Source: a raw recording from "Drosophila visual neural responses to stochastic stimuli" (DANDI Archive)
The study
The authors alter ion channel expression in single cell types of the fly motion-detection circuit and ask how the timing of excitatory and inhibitory inputs relates to the speed tuning of the direction-selective T4 and T5 cells. CT1 is an inhibitory amacrine cell that provides input to T4.

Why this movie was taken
It is one of many recordings of neuron responses to visual stimuli, collected to compare control and manipulated flies; it was not chosen for what it shows. This is a living female control fly with no manipulation listed (CT1_GC6f). Two-photon imaging (930 nm) of CT1 with GCaMP6f, which brightens as calcium rises. One grey fluorescence panel. The part of the optic lobe in view is not stated. The clip is 195 frames, 0 to 59.69 s, about 0.31 s apart, each an average of 4 raw frames (taken as 13 Hz; the file header also says 3 Hz), so faster changes are blurred. Which stimulus was shown, and when, is not stored. Horizontal stripes or uniform background flicker are probably stray stimulus light. Frames appear already motion-corrected, so black margins and jumps may occur; 58 raw frames were moved back. 1 px smoothing, fixed contrast, no bleaching correction. Scale not recorded; the view may be rotated or mirrored.

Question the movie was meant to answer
Does the calcium signal in CT1 of a control fly change during a session of visual stimulation, and if so, when and where?

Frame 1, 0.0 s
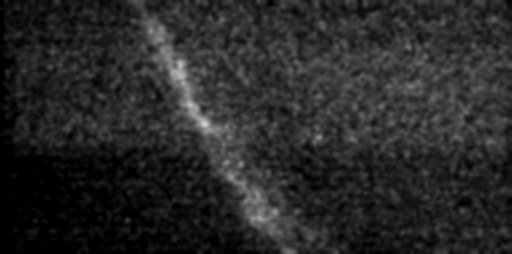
The band crossing the field is probably a layer of CT1 terminals seen edge-on, either medulla layer 10 or lobula layer 1; the record doesn't say which. From other work, a single CT1 cell serves each optic lobe, sending a terminal into essentially every visual column in both layers (PMC5435463, PMC6338461). Each terminal responds almost as a separate unit, to ON contrast in the medulla and OFF contrast in the lobula (PMC7069908). Medulla terminals receive synapses from Mi1, Mi9 and T4 itself (PMC5435463), lobula terminals mainly from Tm9 (PMC8371135). CT1 is GABAergic, and in the medulla it contacts T4 dendrites on their null side (PMC7069908), where the timing of inhibition relative to excitation is thought to help set direction and speed tuning.

GCaMP6f reports calcium in these terminals, so the recording probes whether visual stimulation drives them, together or column by column. At this first moment the terminals show modest, uneven fluorescence, with a few brighter patches that could be individual terminals. One frame cannot separate higher calcium from denser arbor or more indicator, so this is only a starting point. The haze filling the upper part of the field extends well beyond the layer and is probably stray stimulus light, not CT1 calcium.

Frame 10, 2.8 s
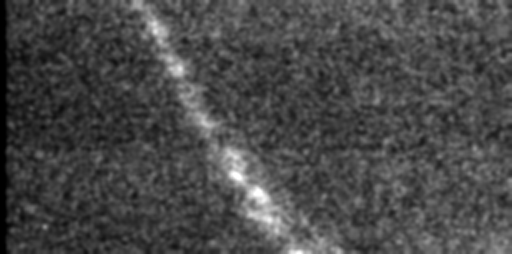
A few neighbouring CT1 terminals in the lower half of the layer probably take in calcium near the end of this interval. Until about 1.8 s the layer changes no more than the stray light does. By 2.5 s this stretch is somewhat brighter, and at 2.8 s two or three compact spots stand out from the terminals beside them, while the upper stretch changes less. Background light has also risen since the start and adds to every terminal, but it is spread too evenly to create such small peaks. Tissue shifting in depth or noise still could, so the rise has to persist to count as a response.

If real, such a patchy rise would fit columnar inputs depolarizing some terminals and opening their voltage-gated calcium channels, with little spread along the thin connecting neurites. The haze moves between frames as horizontal bands that ignore the layer's edges, supporting the earlier reading of stray stimulus light.

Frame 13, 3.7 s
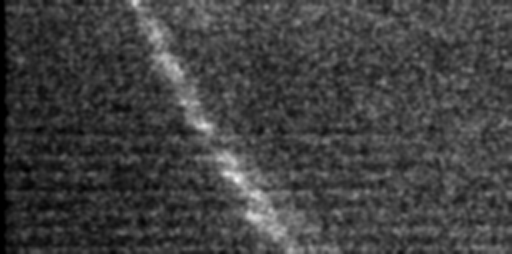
Most CT1 terminals finish a short shared brightening here rather than losing it at once. Measured above the local haze, the layer is brightest at 3.1 s, roughly a quarter above its usual level, and by 3.7 s it is back near that level. The compact spots of 2.8 s look softer at 3.1 s because terminals around them have brightened, so the whole layer carries the change, although the lower stretch still leads.

The haze had peaked one frame earlier, at 2.8 s, and was already falling at 3.1 s, so added light does not explain the later peak. A brief calcium entry shortly after a brighter moment of the stimulus would fit, because GCaMP6f needs a fraction of a second to report calcium and can then fade about as quickly. One such rise could still be noise or a small depth change.

One terminal region midway along the layer looks brightest at 3.4 s, but that image includes strongly shifted frames, which explain its blank upper part and make its brightness a poor measure of calcium. Fine striping appears at 3.7 s and crosses layer and background alike, so it is not CT1 activity.

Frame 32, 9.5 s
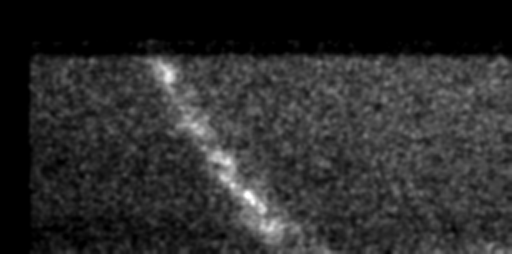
CT1's terminals show no lasting, layer-wide calcium rise over these six seconds, although the stray light changes character. Fine striping, present at 3.7 s, continues until about 8.6 s and then stops. The terminals' mean brightness above the haze during this block is the same as before it, so if the striping marks a change of stimulus, CT1 shows no sustained shared response to it.

What persists is a fixed pattern: a compact spot midway along the layer, with the lower stretch bright beside it, probably reflecting dense arbor and indicator plus resting calcium. That midlayer terminal is the one local candidate. It rises to about half above its usual level at 8.0–8.3 s while its neighbours stay near theirs, and it has faded by 8.9 s. Calcium entering one columnar terminal would fit, but the view slides along the layer at the same time, so a shift in depth could also do it.

The upper-end terminal at 7.7 s exceeds its neighbours in time by little more than noise. At 9.5 s the correction has moved the image largely along the layer, so the bright upper and lower spots cannot be safely matched to earlier terminals.

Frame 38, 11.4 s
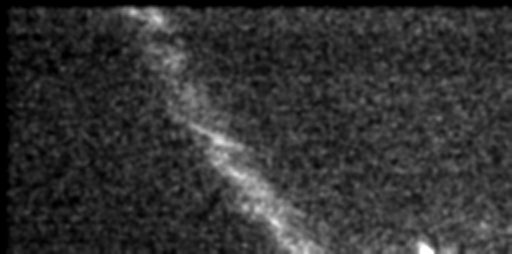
CT1's terminals show no sustained calcium rise here; brain movement probably explains most of the change. At 9.8 s the layer resolves into compact, fairly regularly spaced bright spots, which fits one terminal per visual column. By 10.2 s many of these have softened and the layer looks more diffuse, and it stays so through 10.8 s. Calcium falling in several terminals together could do this. However, a very bright structure beside the layer enters at the field's lower edge at 10.2 s, is lost at 10.8 s and is clear again at 11.4 s, following the shifting view. It is probably a separate labelled process carried in and out of view, not a terminal switching on.

The thin streak crossing the layer at 11.4 s could be a connecting neurite, but it lies where the layer kinks and is absent before, so tissue shearing during the scan is likelier. A living fly's brain moves with its muscles, and this can mimic local calcium signals.

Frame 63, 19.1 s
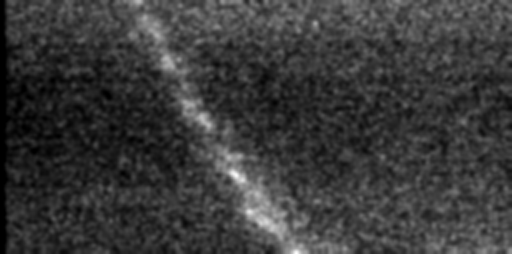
CT1's terminals settle back into a stable arrangement, without a clear sustained calcium rise. From 13.8 to 19.1 s, two bright terminal regions flanking a dimmer gap midway along the layer keep their places, apart from a distortion at 15.4 s. That constancy points to fixed arbor and indicator, with resting calcium, rather than terminals taking turns to respond.

The layer is somewhat brighter at 11.7–12.6 s and is already duller by 13.2 s, before striping returns at about 14 s and crosses the whole field until 18.8 s. The dulling therefore does not follow the striping. Within the striped block the layer brightens modestly at 16.9–17.2 s, most clearly in the terminal region just above the gap, which rises about 40% above its usual level and is back near it by 17.5 s. That is the best candidate here for a brief, local calcium entry, though a small depth change could imitate it. The slight brightening at 18.8–19.1 s stays within the layer's usual fluctuation.

The streak at 11.4 s is gone by 12.6 s, and a similar one appears elsewhere in the distorted layer at 15.4 s, strengthening the shearing explanation over a neurite. The very bright structure beside the layer also leaves as the view recentres, as expected of a separate process outside the usual field.

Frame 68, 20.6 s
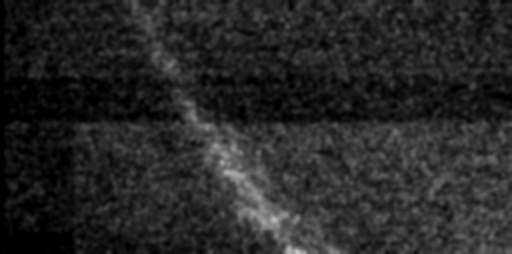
CT1's terminals again show no lasting calcium rise. The lower stretch that brightened at 19.1 s is still bright at 19.4 s, but its sharpest spot softens by 19.7 s, and afterwards the stretch stays only modestly above its surroundings, so that rise fails the persistence test.

The best candidate for local calcium entry is the terminal region just above the dimmer gap. It condenses into a compact bright spot at 19.7 s, while the background is darker, so stray light does not explain it. It is weaker at 20.0 s and more elongated by 20.3 s. A brief depolarization of one column's terminal would fit. However, the upper layer also looks thinner and crisper at 19.7 s, so a small movement or depth change could equally sharpen a terminal that was already visible at 19.1 s.

The upper terminals' fading at 20.6 s is not a calcium fall: the background dims with them, in blocks with straight edges expected from averaging shifted frames.

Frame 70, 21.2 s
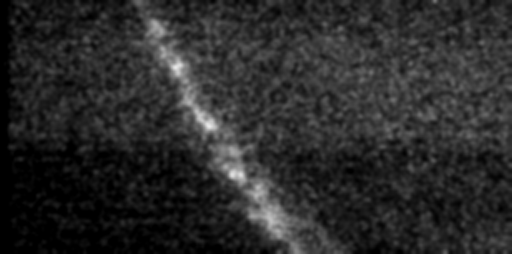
CT1's terminals come back into register more than they respond: most of this interval's brightening probably reflects realignment of the view after a displacement. At 20.6 and 20.9 s the upper terminals are dim along with the tissue around them. The bright patch midway along the layer at 20.9 s sits on the straight edge of a shifted block, so it is poor evidence of calcium entry. By 21.2 s the layer is thin and crisp, with several compact spots that fit separate columnar terminals, and slightly brighter than its usual level. The very bright spot at the field's lower edge at 20.9 s lies on the layer itself, so it is the lowest terminal moving in and out of view, not the separate bright process seen earlier beside the layer.

A compact spot again lies just above the dimmer gap, much as at 19.7 s. Its return with sharper alignment favours a fixed terminal over a brief depolarization there, though a repeated transient remains possible. The lower terminals stay bright while their background darkens, so their signal is not mainly stray light; resting calcium and indicator-filled arbor probably sustain it.

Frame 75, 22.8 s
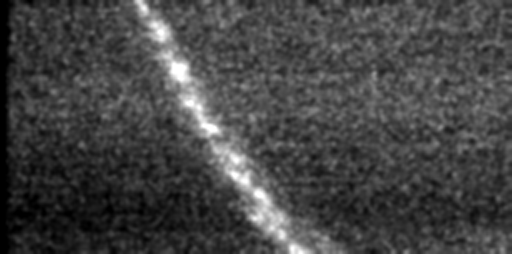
CT1's terminals probably take up calcium together from about 22.2 s, in a shared rise that builds through four successive frames. The layer is briefly dimmer at 21.5 s, while the view slides along it, and has recovered its 21.2 s brightness above the haze by 21.8 s. It then climbs steadily, and by 22.8 s is about half brighter than in the similarly aligned view at 21.2 s. Upper, middle and lower terminals all take part.

Stray light does not explain the start, because at 22.2 s the haze is still dark while the terminals are already brighter. Haze brightens later, but the terminals gain much more. Refocusing after the slide is a weaker explanation than before, since the spots and the dimmer stretches between them brighten in similar proportion and the band is no wider or narrower.

Synaptic drive reaching many columns at once, such as a widespread contrast change, could open calcium channels in each terminal without spread between them. A slower influence on the whole CT1 cell, such as a change in the fly's state, could do the same; nothing here separates these.

The spot just above the dimmer gap returns in the same place at 22.2 and 22.8 s, further supporting a fixed terminal.

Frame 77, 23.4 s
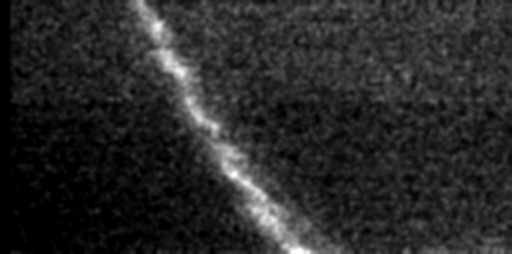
CT1's terminals keep their raised calcium signal through 23.4 s; the layer only looks duller because stray light falls away. Above the local haze, the layer is still rising at 23.1 s, to nearly twice its usual level, and at 23.4 s it is only about a tenth lower, roughly where it stood at 22.8 s. Over the same frame the haze drops by more than a third, which removes light from every part of the picture at once. The rise proposed at 22.8 s therefore passes the test of persistence.

A signal held for over a second is longer than one brief calcium transient, since GCaMP6f can fade within a few hundred milliseconds, so calcium is probably still entering or being held high in these terminals. Upper, middle and lower regions share the elevation, as expected if drive reaches many columns together.

The terminal just above the dimmer gap keeps its place, as do the other spots, which argues against a sideways movement. A lasting shift to a slightly different depth could still raise the whole layer, but the order and relative brightness of the terminals have hardly changed.

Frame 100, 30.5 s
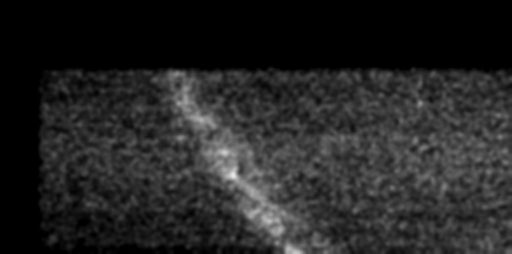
CT1's terminals complete the strongest shared calcium rise so far, continuing the climb that began near 22.2 s. The whole layer peaks at 24.0 s, at about twice its usual brightness above the haze, and stays some 70–80% above it until about 26.2 s. It then declines gradually, to roughly 45% above at 27–28 s and a third above near 29 s, and is almost back to its usual level by 29.8–30.2 s. The elevation thus lasts about seven seconds.

GCaMP6f fades much faster than this, so the slow fall probably follows slowly waning calcium, not the indicator. Widespread visual drive could hold calcium up across columns, but striping begins only at 24.0 s, nearly two seconds after the rise started, so a change of stimulus at the onset of striping did not trigger it. Modulation of the whole cell with the fly's state is as plausible. Stray light stays similar from 25.8 to 28.0 s while the terminals fade, so it does not explain the decline. Slow drift in depth remains possible, although the terminals keep their order, spacing and relative brightness.

Upper and lower ends rise somewhat more than the middle, so the gain is not uniform. The blank, blurred view at 30.5 s accompanies a large shift, but by then most of the decline had already happened.

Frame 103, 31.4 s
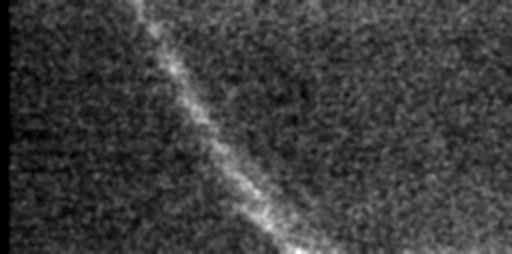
CT1's terminals are back at their usual brightness, so the long shared calcium rise has ended. At 30.5 and 30.8 s the layer looks broad and blurred, and by 31.4 s it is a thin, nearly continuous band with modestly brighter patches, probably neighbouring columnar terminals with resting calcium and dense arbor. Once the view is realigned, the layer above the haze is no brighter than in the quiet first twenty seconds. The low brightness is therefore not just a product of the shifted view: calcium had largely cleared, or a depth drift had reversed, before the displacement. The displacement ran largely along the layer, where motion correction can easily slip, so true brain movement is uncertain.

The upper terminals' extra dimness at 31.1 s is not reduced calcium, because surrounding tissue darkens with them above a straight edge from averaging shifted frames. The lower stretch stays visible at 31.4 s without rising, so nothing indicates a second shared rise here. A weak or brief response during the misaligned frames would be missed.

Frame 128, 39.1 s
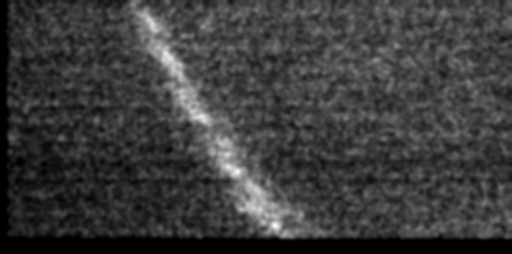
Most CT1 terminals brighten together at 31.7 s, a smaller shared rise than the one at 24 s, in which the upper pair is strongest. The layer goes from its usual level at 31.4 s to about a quarter above it at 31.7 s, when compact spots stand out along its whole length against a dark mid-field background, so stray light does not explain it. The lower stretch rises nearly as much as the upper pair at first. The layer then wavers, staying about a fifth above its usual level on average until about 34.5 s. Brief calcium entry in many columns would fit, with the upper two terminals driven harder or simply richer in arbor. The layer also sharpens from a blurred state, so a return to focus remains a serious alternative.

Striping returns at about 34.2 s while the terminals are still raised, and lasts until about 38.8 s. By 35.1–35.4 s the layer is near its usual level; it brightens again briefly at 35.7–36.0 s and then stays near baseline to about 38.5 s. The terminals therefore show no sustained response tied to the striping.

At 37.8 s compact spots return at nearly the same upper positions, strengthening the case for fixed columnar terminals. The brighter, smoother band at 39.1 s comes with a shifted view, so it is not yet a response.

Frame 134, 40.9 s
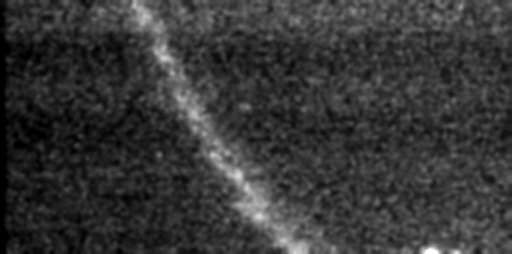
Most CT1 terminals brighten briefly at 39.4 s, and the upper pair most of all. The layer above the haze is about 40% brighter than usual in that frame, having climbed since about 38.8 s. The upper two rise by about three quarters or more, while midlayer and most lower terminals rise by roughly a quarter to a third. The background is darker than at 39.1 s, so stray light does not explain this. By 39.7 s most of the layer, including the middle, is weaker, and by 40.0 s the midlayer is below its usual level while some lower spots stay distinct. A short calcium entry shared across columns would fit, with stronger drive or denser arbor in the upper pair. The pair slides along the layer with its spacing kept, as fixed terminals would under brain movement or slipping correction.

That same displacement leaves refocusing as a strong alternative: the band was smooth at 39.1 s, blurs as the view shifts at 40.3–40.6 s, and is thin and nearly spotless at 40.9 s. The loss of spots therefore need not mean calcium has fallen. The very bright neighbouring structure reappears with the shift, again fitting a separate process carried into view.

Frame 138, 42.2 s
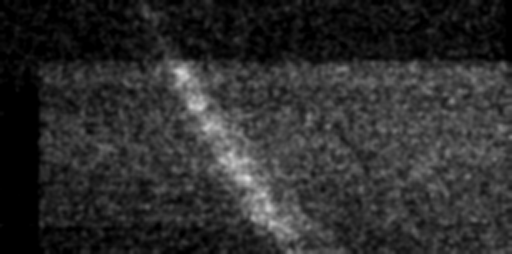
One upper CT1 terminal may have a brief calcium rise, but most of this interval again looks like the layer returning to focus and then slipping. Along the nearly spotless band of 40.9 s, this terminal brightens by 41.2 s and is a compact spot at 41.5 s, then is weaker and more spread out by 41.8 s. Background light rises with it at first, but changes too little nearby to explain the fading. Calcium entry and clearance in one columnar terminal would fit, with the thin neurites limiting spread to its neighbours. A small depth change could also sharpen and soften it, and the patches below rearrange from frame to frame, which suggests noise or motion.

The lower terminals stay moderately bright without a clear shared rise. The spots' return supports defocus as the cause of their earlier loss. At 42.2 s the upper terminals have not shut down: the blank strip comes from shifted frames, and the displacement, largely along the layer, makes matching terminals unsafe.

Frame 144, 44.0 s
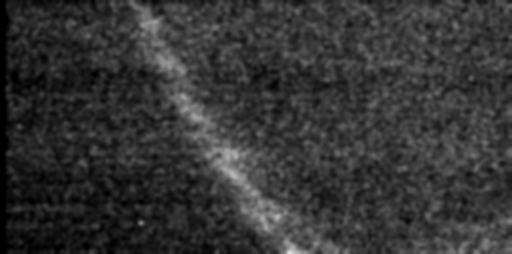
CT1's terminals may share a brief calcium rise around 42.8–43.1 s, though the view shifts on either side of it. At 42.8 s the layer resolves into a chain of compact bright terminals against a fairly dark background, so stray light does not explain their brightness. Most of the layer is still bright at 43.1 s, with the two upper terminals near their earlier places but less sharply defined. The lower terminals, outside the blank strip left by shifted frames, look weaker at 43.7 s than at 43.4 s. By 44.0 s nearly the whole layer is duller and smoother, while the background has not fallen to match; only its lower end stays bright.

A widespread input waning across many columns, with calcium cleared in each terminal, would fit this fading within about a second. But spots and brightness are lost together across a displacement, as at 40.9 s, so defocus is at least as likely. The upper terminals' dimness at 43.4–43.7 s is not evidence of calcium loss.

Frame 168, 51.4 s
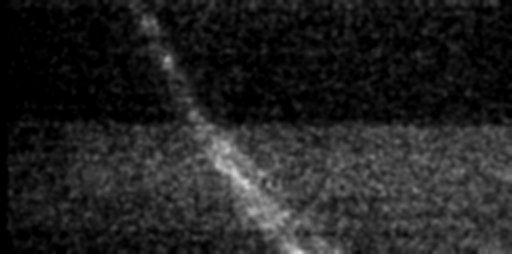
Two upper CT1 terminals and part of the lower stretch probably share a small calcium rise around 48.9–49.5 s. The terminals first re-emerge from the smooth layer by 45.2 s, when the one just above the dimmer gap is distinct, which again suggests refocusing. The upper pair and part of the lower stretch then brighten by 48.9 s, when the layer as a whole is about 15% above its usual level, and the upper pair is weaker at 50.2 s even though the haze around it has not fallen, so stray light does not explain that fading. Stronger drive to some columns followed by calcium clearance would fit, but the change is little above the layer's usual fluctuation and a slight view shift at 48.9 s leaves focus as an alternative.

Terminals stay distinct and the layer stays near its usual brightness through strong striping from about 44.5 to 49 s, weakening the link I guessed between striping and a dull layer.

At 51.4 s the upper terminals dim above a straight edge, but remain visible against nearly black tissue. Their signal falls by about a third while the haze falls by about four fifths. Lost stray light therefore explains most of the darkening, with some averaging of shifted frames probably explaining the rest. Neither shows calcium falling, and the brighter-lit lower stretch shows no response.

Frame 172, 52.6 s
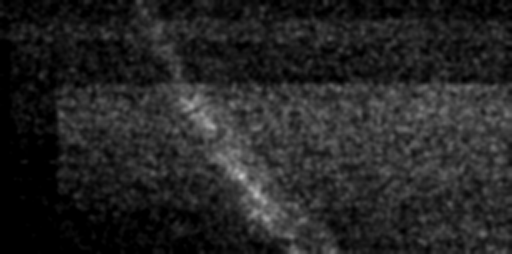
CT1's terminals show no convincing shared calcium rise here. The upper pair is back at nearly the same positions by 51.7 s as haze returns around it, supporting the view that its dimness at 51.4 s was not calcium loss. The lower stretch loses its broad brightness as the haze there falls, so that was largely added light.

The best local candidate is a terminal region in the lower-middle layer, brighter at 52.0 s and weaker at 52.3 s. It shifts with the view as a fixed columnar terminal would, and brief calcium entry and clearance is possible. However, the background dims too and the whole layer softens, so reduced stray light or defocus explains it about as well.

At 52.6 s the upper terminals fade above a cornered block edge, by about half and together with the tissue beside them. This is a sign of averaging displaced frames rather than inhibition or calcium loss.

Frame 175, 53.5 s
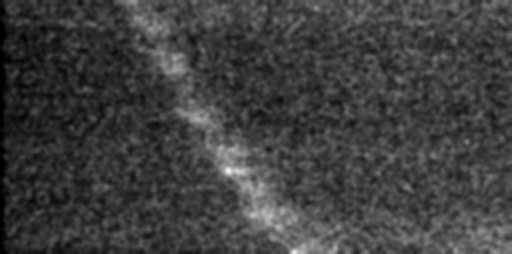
CT1's terminals mostly come back into register here, and only one local calcium rise is plausible. The lower-middle layer has no matching sharp spot at 52.9 s, but a compact one stands out at 53.2 s and holds its place at 53.5 s without a comparable rise in the tissue beside it. Stronger drive to one column could open that terminal's calcium channels, with the thin neurites limiting spread. However, the spot is very small and drawn out along the scan direction by 53.5 s, where the layer also looks jagged, so noise, shearing or a focus change could produce it.

An upper terminal is visible inside the dim strip at 52.9 s and occupies nearly the same place at 53.2 and 53.5 s as the block edges disappear. Its recovery therefore supports displaced-frame averaging, rather than calcium loss, as the cause of the dimness at 52.6 s. The lower stretch, brighter at 52.9 s, softens by 53.2 s, so there is no sustained, shared response.

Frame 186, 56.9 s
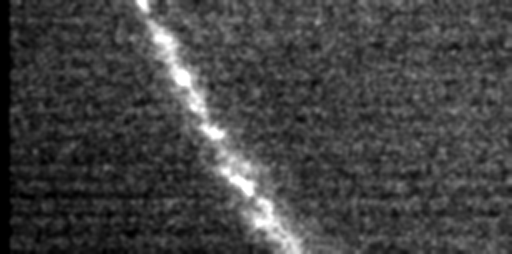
CT1's terminals probably take up calcium together by 56.9 s, the second large shared rise after the one peaking at 24.0 s. An upper terminal brightens by 54.8 s, then the whole layer dulls through 55.4–55.7 s, below its usual level. It recovers by 56.0 s, stands about 40% above usual at 56.3–56.6 s, and reaches about 80% above at 56.9 s. The background shows no comparable increase, so stray light does not explain it. Refocusing could account for much of the step to 56.3 s. The layer was already crisp then, however, and almost every terminal rises further, so focus alone is a weaker explanation for the later rise. A depth change accompanying the view shift at 56.9 s remains possible, and persistence is untested.

Widespread synaptic drive could open calcium channels across many columns at once. Striping had returned by 54.5 s, about two seconds before the rise, whereas the rise to 24.0 s began before its striping. If striping marks one stimulus block, neither rise is simply locked to its start, and a change in the fly's state could equally engage the whole cell.

The small lower-middle spot from 53.2–53.5 s recurs in place at 54.2 and 54.8 s, making a fixed terminal likelier than the noise I considered.

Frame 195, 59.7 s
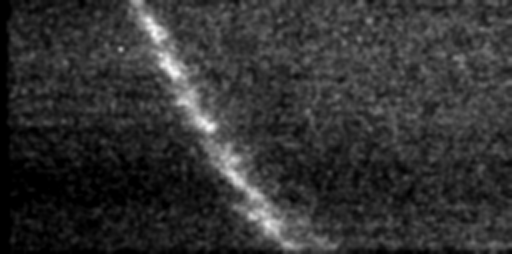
CT1's terminals hold the shared calcium rise through to the end of the recording, losing only a small part of it. The layer is brightest at 56.9–57.2 s, about 80% above its usual level, then drops to about 60% above by 57.5–58.5 s and stays at roughly that height to 59.7 s. The fall from 57.2 to 57.8 s happens without a matching background fall and with the terminals still distinct, so a partial calcium decline is likelier than defocus. The response proposed at 56.9 s therefore persists for nearly three seconds. GCaMP6f would have faded within a fraction of that, so calcium was probably kept high by continuing entry.

The best comparison is 56.9 with 58.5 s: the view returns to nearly the same alignment and the spots recur in the same order, with most of the layer dimmer. The upper pair stays the most raised, about 80–100% above usual, while the midlayer settles nearer 45%. Its flicker at 58.8 s is within the remaining variation, so it is not a separate event.

At 59.7 s the layer looks smoother because haze falls over its lower part, but above the haze it is nearly as bright as at 58.5 s. Depth drift to a brighter plane remains the main alternative, and the recording stops before the signal returns to baseline.

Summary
CT1 is a GABAergic amacrine cell. From other work, its terminals respond almost independently, one per visual column, to ON contrast in the medulla and OFF contrast in the lobula, and inhibit T4 and T5 (PMC7069908). The band is probably a layer of such terminals, with calcium reported by GCaMP6f. For most of the minute they keep a fixed bright-and-dim pattern and fluctuate around a steady level. Two large shared rises stand out. The first begins near 22.2 s, peaks at 24.0 s at about twice the usual brightness, and fades over some six seconds. The second begins near 56 s, peaks at 56.9–57.2 s about 80% above usual, and is still about 50% above when recording ends. Smaller shared rises occur near 3.1, 31.7, 39.4 and 43.1 s, the later ones close to displaced views. Striping alternates with uneven background flicker in blocks of about five seconds, repeating every ten. Almost all displaced views fall in the unstriped blocks.

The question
Yes, probably. CT1 calcium changes along the whole visible layer at 22–29 s and from 56 s onward. Haze does not rise enough to explain either, and the terminals' order, spacing and band width stay the same, which argues against defocus, though slow depth drift is not excluded. The upper pair gains most in the second rise. Neither rise is locked to the alternating blocks: the first starts before striping, the second about two seconds into it, and the other striped blocks show no comparable rise. A small link to the stimulus is more likely. During the unstriped blocks the layer tends to brighten about one frame (0.3 s) after brighter haze, by roughly 8% either way (correlation about 0.4), with no link at zero delay. If haze is stimulus light, this fits a weak ON response and hence the medulla. Stimulus times are missing, and averaging hides fast signals.

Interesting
First, terminals of a cell thought to work column by column rise together for seconds, far longer than GCaMP6f's decay. Two other control flies show no comparable doubling. A change in the fly's state could modulate the whole cell, or the focal plane could drift. Confidence in the rises is high, in a calcium cause moderate. Recording walking and grooming beside a calcium-insensitive red marker would separate these.

Second, the layer follows the background flicker by about 0.3 s, and the same delay appears in both other control flies. Confidence is moderate. Aligning terminals to logged full-field luminance, layer by layer, would test it and show whether the response is ON or OFF.

Third, displaced views cluster in the unstriped blocks. The fly may move more under that stimulus, or changing light may mislead motion correction. Confidence in the clustering is high, in either cause low. Correcting motion on the red marker, with a camera on the fly, would tell.

